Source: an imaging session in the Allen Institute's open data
# One extra step of a water spout changes which motor cortex cells answer a reward

A mouse earned 50 rewards in this session by using one neuron in its motor cortex to pull a spout towards its mouth. Every reward was the same measure of water. Yet the surrounding cortex answered in two different ways, with one group of five cells dominating after some rewards and another five after the rest.

The difference followed a quirk of the apparatus. On 16 trials the spout slipped in an extra step before the tongue stopped it, and came to rest about 0.7 mm closer. That small displacement was written in the cells' activity for many seconds. What looks on average like a reward signal depends strongly on where an object sits in front of the face.

The neuron in charge of the spout held a second surprise. It was about three times more active at rest than when its activity could earn water.

## The circuit and the task

Layer 2/3 of motor cortex receives input from sensory cortex and the thalamus, and passes its output to other cortical areas and to the deeper neurons that command movement. It is therefore well placed to combine what the animal feels with what it is doing.

Twenty-two hand-picked cells were followed 125 µm below the surface of primary motor cortex, in a male mouse nearly four months old, head-fixed in a tube. Its excitatory neurons made the slow calcium indicator GCaMP6s, which was imaged about 19 times a second. Activity is given here as the percentage by which fluorescence exceeds a cell's quiet baseline. A silent cell reads roughly 10–20%, and 200% is a large response.

One cell, the conditioned neuron, controlled the spout. Each trial began with the spout withdrawing, followed by a start cue. Whenever the neuron's fluorescence passed a threshold, the spout advanced in steps of 0.68 mm, faster for brighter signals and with a delay of about 0.2 s. Nine steps within ten seconds brought it into the reward zone, where a lick released water. The spout then stayed put until the next trial, which could not start until the neuron had fallen quiet. The task also scheduled a few seconds of blue light after each trial. No stray light shows in the signals, but if the lamp was on it could have influenced activity between trials.

The mouse won 50 of 88 trials in 28 minutes. The same cells had been recorded beforehand during five minutes without a task. In a published version of this experiment, mice typically raise the conditioned neuron's activity within tens of trials while most of its neighbours change little (Daie and colleagues, bioRxiv, 2026).

## An extra step selects a different group of cells

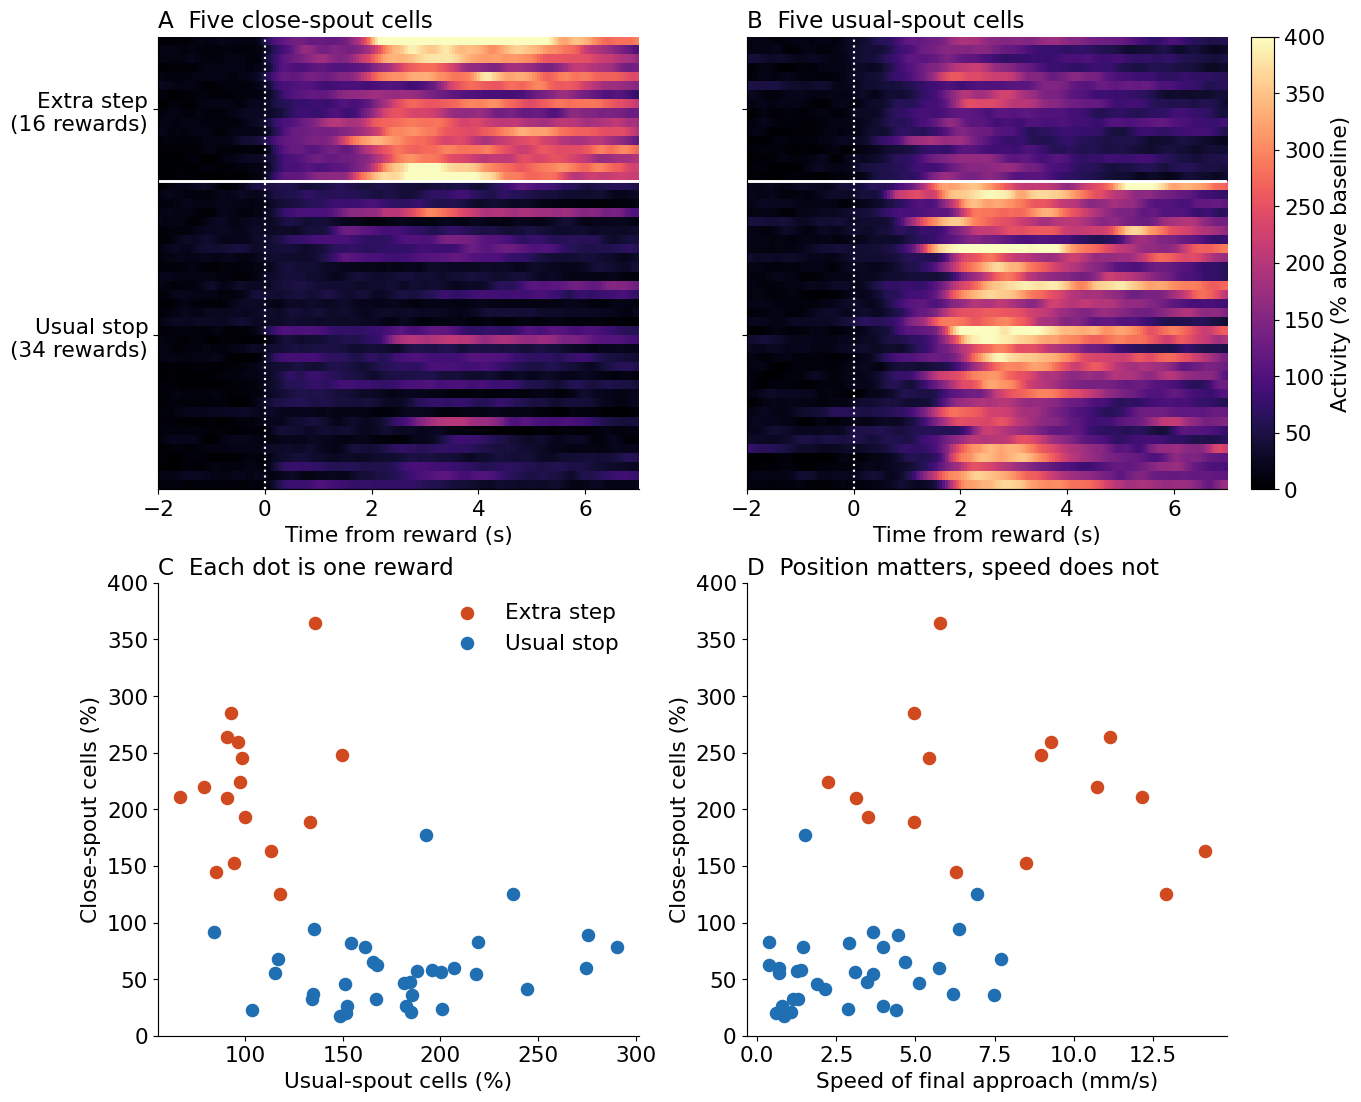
Ten of the 22 cells became strongly active after reward, and six others were suppressed. The ten were almost silent at rest. They exceeded 100% for only 0.5% of the rest period, compared with nearly half of the time between one and five seconds after a reward.

The spout could keep stepping until the rewarded lick, which typically came a tenth of a second after it entered the zone. On 34 trials it stopped at the usual ninth step. On 13 it took a tenth, and on three an eleventh, which the end of the track cut short.

Five "close-spout" cells averaged 219% over the five seconds after an extra-step reward, and 58% after a usual one. Five "usual-spout" cells leaned the other way, at 103% and 180%. The first preference was clear in all five members. The second was uneven: strong in one cell (140% against 354%), and moderate to absent in the others.

The population's activity revealed where the spout had stopped on 49 of 50 held-out rewards. Always guessing the usual stop would score 34, and the best of a thousand shuffles scored 40. Activity shortly before the spout arrived gave no such prediction.

Extra steps tended to follow bigger bursts in the conditioned neuron and faster approaches, and they came with more tongue contacts (a median of 11 against 7). None of these explains the close-spout response. Among approaches of similar speed, the close-spout cells still gave 233% against 62%. Among rewards with similar lick counts, they gave 213% against 69%. The extra step alone accounted for 76% of the variation in their response from reward to reward. Adding speed, burst size, licks, trial duration and time in the session raised that only to 77%. All five kept their preference after allowing for these factors, whereas only two usual-spout cells did. The effect was as strong in the second half of the session as in the first, and the measured displacement of the brain did not differ between the two kinds of reward.

The likeliest cause is physical. At the closer stop the spout may press on the lips or whiskers, or make the mouse hold its jaw or paws differently. Either would deliver a different pattern of input to motor cortex. The two groups need not inhibit each other. Their responses were opposed across all rewards (correlation −0.51), but the opposition vanished among rewards with the same stop (about +0.2). Two inputs switched by the spout would be enough.

## Most of these cells wait for licking to end

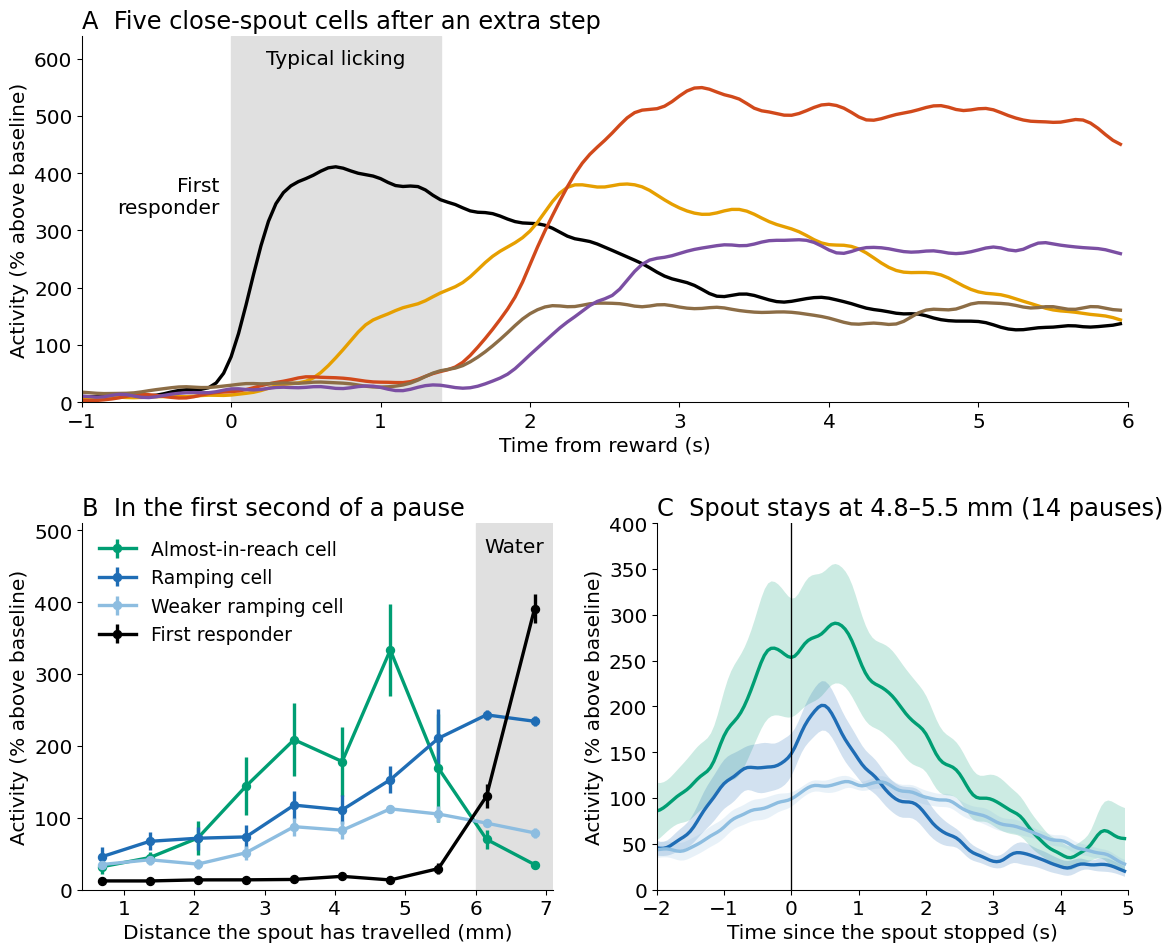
The close-spout cells did not start together (panel A, one line per cell). One "first responder" reached half of its peak 0.15 s after the reward. Its activity on the two kinds of trial separated about 0.15 s after the extra step, as would be expected of a response to contact. The other four reached half of their peaks at 1.4, 1.8, 2.1 and 2.3 s.

By then the tongue had usually stopped touching the spout, since licking lasted about 1.4 s after an extra step and 0.9 s otherwise. Across both groups, seven of the ten cells reached half of their peak 0.5–1.0 s after the last lick. In seven of the nine slower cells, a longer bout at the cell's preferred stop meant a later response (rank correlations of 0.39 to 0.80). Once, the mouse licked for three seconds, and the four late close-spout cells reached half peak only at 3.3–4.3 s.

The activity then faded only slowly. When the spout was still in place 7–9 s after a reward, the close-spout cells stood at 173% on six extra-step trials and 28% on ten usual ones. During one stay of 48 s they went on producing fresh bursts, which the slow decay of the indicator cannot explain. Within four seconds of the spout's withdrawal they were back at baseline.

Water was not always necessary. On seven missed trials the tongue touched a dry spout that had stopped short. The strongest usual-spout cell averaged 240–370% after four of these bouts, while the close-spout group never averaged more than 25%.

These cells therefore seem to describe the situation after licking, with a spout still at the mouth. One guess is that they follow steady contact once the tongue is withdrawn. Another is that they accompany a movement such as swallowing or wiping. Continued licking that missed the sensor is also possible, and no film of the face was available to decide.

## Other cells briefly report the spout's approach

Sensitivity to the spout began well before the reward zone. It often paused on its way in, so that cells could be compared in the first second after it stopped at different distances (panel B above).

One cell preferred a spout that was almost in reach. It averaged 49% after stops in the first 2 mm of travel and 287% after stops at 4.8–5.5 mm. It dropped back to 54% once the spout was in the reward zone, although drinking could contribute to that fall. It was just as active during near pauses in which the tongue never touched the spout.

A second cell ramped across the same three ranges, from 63% to 170% to 245%. A third ramped more weakly, from 37% to about 110%. All three followed distance after allowing for time elapsed in the trial (correlations of 0.53 to 0.66), and all three rose on trials that were never rewarded. Allowing also for the number of recent steps left correlations of about 0.45 in the first and third cells but only 0.2 in the second, which mainly followed how much the spout had just moved. The first responder was silent over nearly the whole track, then climbed from 28% to 128% to 380% across the eighth, ninth and tenth steps, the last two with water.

The three approach signals did not last (panel C). In 14 long pauses at 4.8–5.5 mm, they fell within five seconds from 282% to 50%, from 181% to 26% and from 116% to 41%, although the spout had not moved. Most of these pauses outlasted the trial, but the two stronger cells also faded while a trial was still running. These cells thus announce the spout's advance without holding a record of where it stands.

In the published apparatus, a pole on the spout lets the whiskers sense its position (Daie and colleagues). Whisker sensory cortex contains both ramping and peaked tuning for the distance of a wall (Sofroniew and colleagues, eLife, 2015). Inherited touch signals that fade once the object is still are therefore a plausible source. Brief expectation of water, or attempts to reach the spout, could produce similar curves.

## The conditioned neuron is most active when it cannot earn water

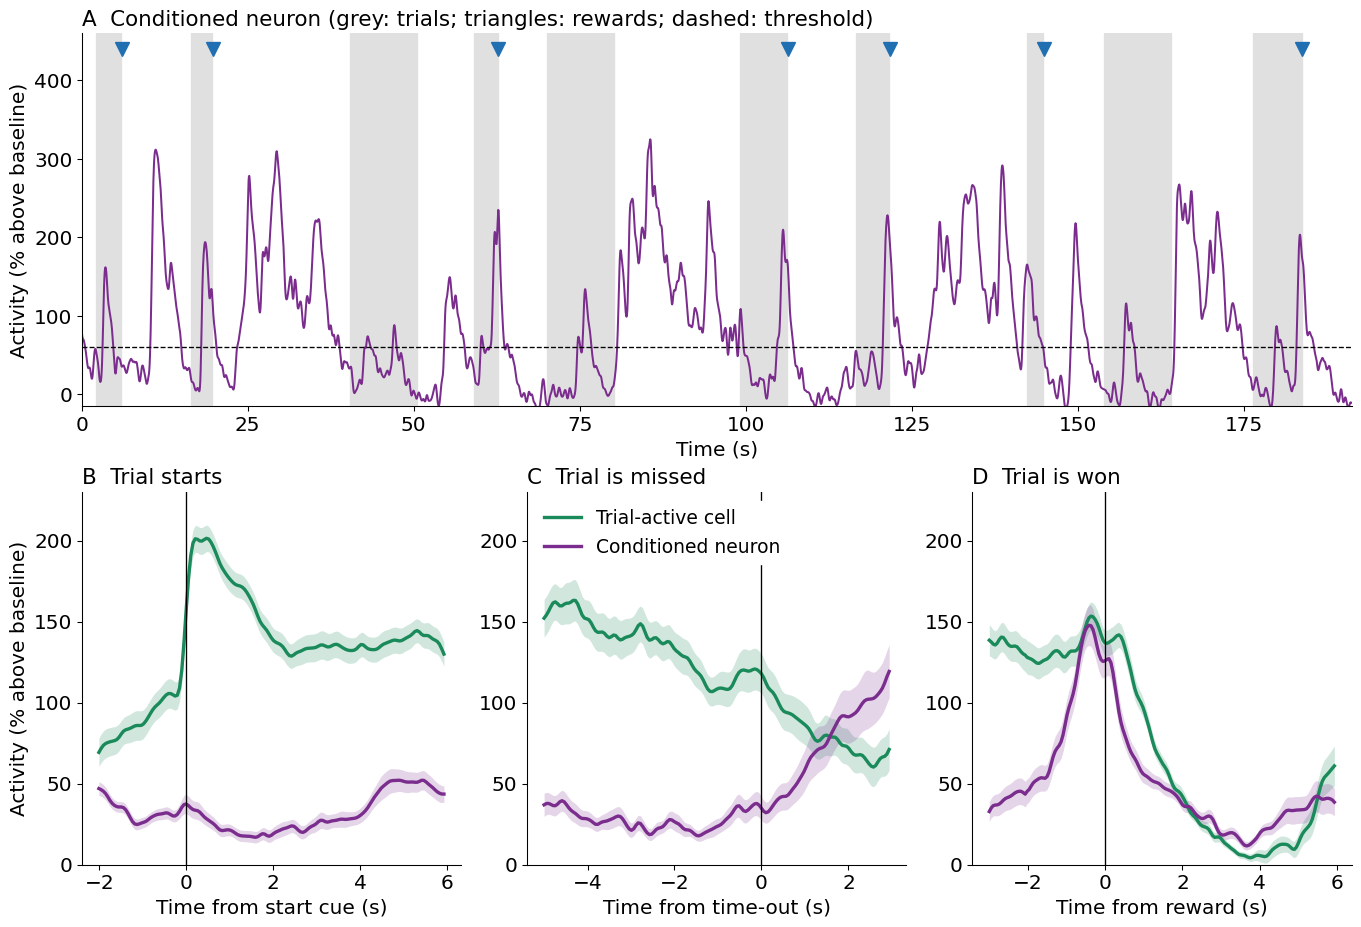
The conditioned neuron averaged 113% at rest, 98% between trials and only 32% during trials. It was above threshold for 67%, 52% and 20% of those periods. Of all its signal above threshold in the task, 87% fell between trials, which made up 57% of the time. This activity was costly. It held up the next trial for about six minutes in total, and once for 41 s.

The rules exaggerate the contrast, because trials begin only when the cell is quiet and intervals stretch for as long as it stays active. In the part of the interval that it could not prolong, it averaged 54%. But a lull at rest was short-lived: one to three seconds after a comparable quiet moment, the cell was back at 86%. One to three seconds after a real start cue it was at 20%. Something about the trial kept it down.

Applying the spout's rule to the recorded activity makes the same point. The rule reproduces 81 of the 88 real outcomes. Applied to the resting activity, it wins 92% of ten-second stretches, or 84% of those that begin in a lull. The working mouse won 57%.

After missed trials the neuron rose from 22% to 90%, but such a rebound is expected, since misses are by definition quiet trials. When quiet, it came on about as often in the two seconds after time-out (36% of occasions) as in any two of a trial's last six seconds (about 30%). Suppression was deepest earlier in the trial, when that figure was 12%.

Cells that fall silent when an animal becomes active are well known. In whisker motor cortex, about half of layer 2/3 neurons reduce their firing as whisking begins (Sreenivasan and colleagues, Neuron, 2016). In deeper motor cortex, movement suppresses some neurons by damping the voltage fluctuations that make them fire during quiet wakefulness (Schiemann and colleagues, Cell Reports, 2015). The conditioned neuron may be such a cell. If so, becoming alert and trying for water would switch off the very neuron the mouse needed. This is an inference, since neither body movement nor pupil size could be measured.

## Another cell does the opposite, and answers the spout's movements

Eight cells increased their activity at the start of a trial. The strongest, shown in green above, rose on 95% of trials, by 98 percentage points on average. Its jump began after the spout started to withdraw and just before the cue, so the withdrawal was probably its trigger. A single forward step also raised it, by about 50 points. It averaged 148% through the trial, compared with 44% at rest, and fell to 11% a few seconds after reward. Even at rest it tended to be active when the conditioned neuron was not (correlation −0.28).

Its jump at the start of a trial was larger after a reward than after a miss, at 117 against 71 points. Much of that gap came from extra-step rewards, which left the cell quieter beforehand, but it reached about 225% after either kind of reward and only 150% after a miss. The sensation of a spout leaving the mouth could explain this, as could greater engagement after success. Behaviour showed no such carry-over. The mouse won 52% of trials that followed a reward and 62% of those that followed a miss, a difference within chance.

This cell may also explain an abrupt change in the mouse's fortunes. In eight warm-up trials, for which no cell activity was saved, the mouse won every time in 1.2–2.6 s. The last settings stored before the warm-up name this trial-active cell as the controller. With the conditioned neuron in charge, the median win took 7.0 s. If those settings applied, the warm-up may have needed little skill, because a cell excited by the spout's movement would keep the spout moving.

## Wins come from solitary bursts, and learning is uncertain

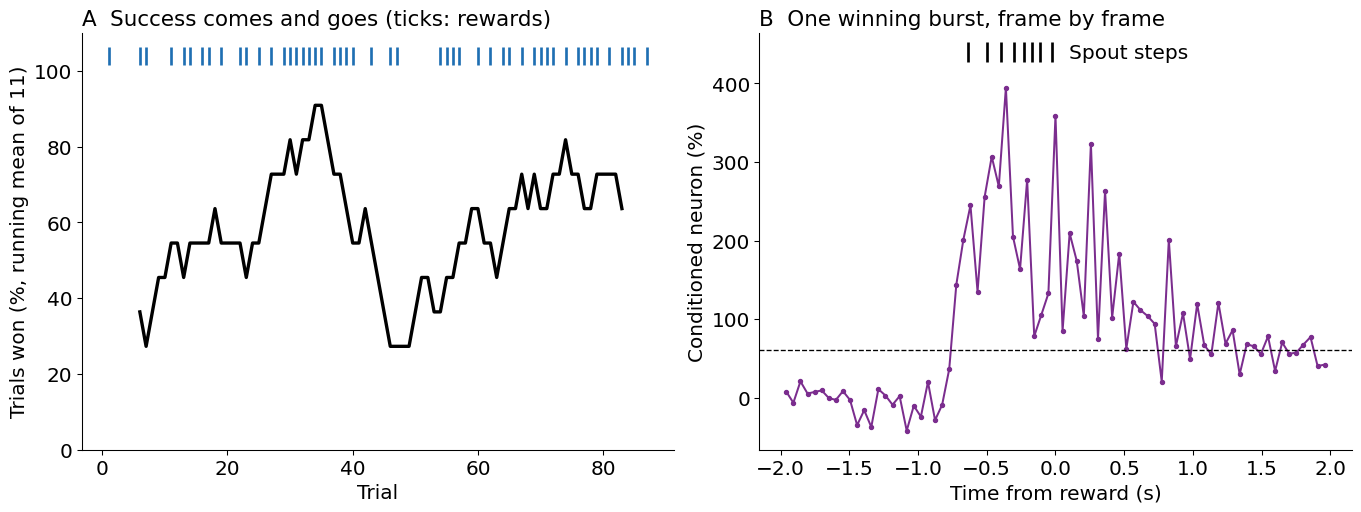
Success rose from 9 of the first 20 trials to 15 of the next 20. It then fell to 3 of 13, and recovered to 23 of the last 35. The first 40 trials trended upwards (p = 0.014), but the same outcomes in random order give an equally convincing opening run about one time in six, and as deep a slump one time in four. There was no reliable trend over the whole session, and wins did not get faster.

Between the first and second sets of 20 trials, the conditioned neuron's activity in the average trial grew from 32% to 55%. Its overall activity, including the intervals, doubled from 44% to 91%. During the slump, overall activity stayed high at 95% while activity within trials sank to 31%, recovering only to 40% afterwards. The early gain could be learning, but a general drift towards a calmer state would look much the same.

Wins usually came in a rush, with a median of seven of the nine steps falling in the last two seconds. The bursts that launched the spout from a standstill came late, a median of 5.5 s after the cue. Across 43 of them, 33 in winning trials, the conditioned neuron rose by 95 points just before the spout moved, while no other recorded cell rose by more than about 6. A general surge of excitation did not drive these bursts. The start-responsive cells were fading, though as a group not reliably faster than at the same point in trials without a burst. The trial-active cell did fall further, by 29 points against 16 (p = 0.02). One guess is that the bursts are brief escapes from suppression as trial-related activity slackens. Whether the mouse brought this about deliberately is unknown.

The jagged top of the burst in panel B is not neural. Each spout step was followed by an oscillation of about 11 cycles a second in several cells' signals, too fast for this indicator and almost certainly vibration of the image. It multiplied the conditioned neuron's frame-to-frame scatter by 2.5. It did not start the bursts, which had already reached 158% on average before the first step. It may have helped at the margin: smoothing away all fast fluctuation, including ordinary noise, cut the predicted wins from 47 to 41.

## What this session adds

These are 22 selected cells in one mouse, so their proportions do not describe motor cortex as a whole. Their signals also include some light from surrounding tissue. Shared background cannot easily produce cells that move in opposite directions, prefer different distances and start seconds apart, but it could contribute to the smallest effects.

Within those limits, the session shows that layer 2/3 cells can be sharply sensitive to the physical consequences of a brain-controlled device. With the spout less than a millimetre closer, one group's response to an identical reward was nearly four times as large. It also shows that a neuron's liveliness at rest can be a poor guide to how well it will serve as a controller, because the task itself may suppress it.

